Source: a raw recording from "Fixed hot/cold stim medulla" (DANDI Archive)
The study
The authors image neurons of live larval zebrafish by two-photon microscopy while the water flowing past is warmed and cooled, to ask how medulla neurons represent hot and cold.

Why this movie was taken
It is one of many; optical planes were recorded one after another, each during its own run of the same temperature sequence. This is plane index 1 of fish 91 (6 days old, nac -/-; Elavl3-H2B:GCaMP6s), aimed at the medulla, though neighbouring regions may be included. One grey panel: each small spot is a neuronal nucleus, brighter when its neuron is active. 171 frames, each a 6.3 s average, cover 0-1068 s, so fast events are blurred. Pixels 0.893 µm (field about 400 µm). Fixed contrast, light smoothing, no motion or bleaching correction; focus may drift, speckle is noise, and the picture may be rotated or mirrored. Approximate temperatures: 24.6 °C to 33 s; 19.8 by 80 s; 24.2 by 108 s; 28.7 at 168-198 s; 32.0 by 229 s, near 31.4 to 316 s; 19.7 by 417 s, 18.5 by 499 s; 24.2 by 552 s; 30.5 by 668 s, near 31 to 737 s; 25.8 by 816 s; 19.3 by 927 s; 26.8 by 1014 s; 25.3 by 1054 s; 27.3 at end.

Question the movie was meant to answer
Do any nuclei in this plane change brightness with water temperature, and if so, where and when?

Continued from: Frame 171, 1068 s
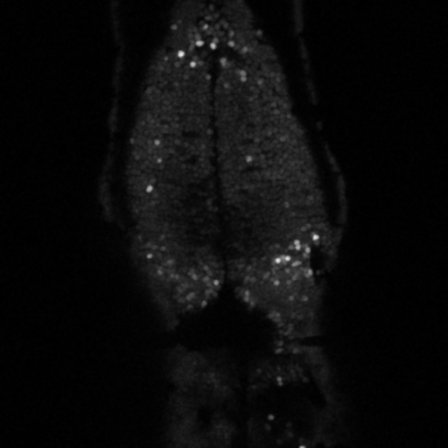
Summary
This plane probably lies in the dorsal medulla: deeper planes of the same fish show the hindbrain tapering to the spinal cord. Temperature reaches these neurons indirectly; in other larval zebrafish work, trigeminal sensory neurons relay it to hindbrain circuits. Firing admits calcium, which the nuclear sensor reports over seconds. Most neurons stayed quiet, while scattered groups switched on in every cooling. Flank and tip nuclei and both rounded lobes began to rise first, followed by groups on both sides of the cleft, which passed half of their cold level at 21–22 °C in all three coolings, at about 65, 397 and 898 s. They stayed bright through the holds near 19 °C and fell past the same level at about 95, 521 and 991 s, again near 21–22 °C. In warm water, other groups fired in episodes that often followed smeared averages. The brain also moved repeatedly through focus, notably into narrow layers around 130, 560 and 1030 s, so much nuclear turnover is not firing. Another plane of this fish makes most of the same slow shifts on the same schedule, so a delayed thermal or mechanical effect probably contributes, alongside sudden movement.

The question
Yes, for cold. Nuclei on both sides of the cleft, strongest toward the rounded end, brighten in cold water and switch off on rewarming; flank, lobe and tip nuclei do so less selectively. The best evidence is their activity at 427–503 s and 911–980 s, with fading by 515–528 s and 986–993 s while the layer closely matched. Near 24 °C at 383 s, in a layer close to that of 459 s, they were about four times dimmer. Two other planes of this fish and two other fish also show many more active nuclei below 20 °C. Persistence in the cold hold, and on and off points near the same temperature, suggest that many cells report cold itself, not only cooling. Warming responses are unproven: rows beside the cleft and nuclei by the hollow brighten around 157–182, 214–245 and 635–685 s, but depth shifts and probable movement accompany them. Cold could also act through arousal, and no run held temperature constant.

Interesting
1. The cold-active cleft cells rise and fall almost equally on the two sides. They could be a paired population serving both sides of the body. Moderately sure; a volumetric repeat registered to a brain atlas, with transmitter markers, would identify them.

2. Flank, tip and lobe cells begin to rise in mild cooling (364–390 and 792–836 s), whereas most cleft cells wait for 21–22 °C. The first groups might encode cooling and the second cold level. Fairly sure of the cleft threshold, less of the separation, because depth shifts blur flank onset. Cooling at different speeds to the same temperature, then holding, would separate them.

3. Bursts in warm water look movement-linked: seven of the eight most smeared averages fall while the water warms and none below 21.5 °C, and cleft rows brighten just after several of them. At 289 s cleft nuclei on both sides flared in steady 31 °C water just before the brain jumped, so these regions are not purely cold-driven. In the lobe with the hollow, burst nuclei lie mostly apart from the cold-recruited ones. Moderately sure of the bursts, unsure of their cause; tail tracking with depth correction would test whether heat drives movement and movement drives the firing.

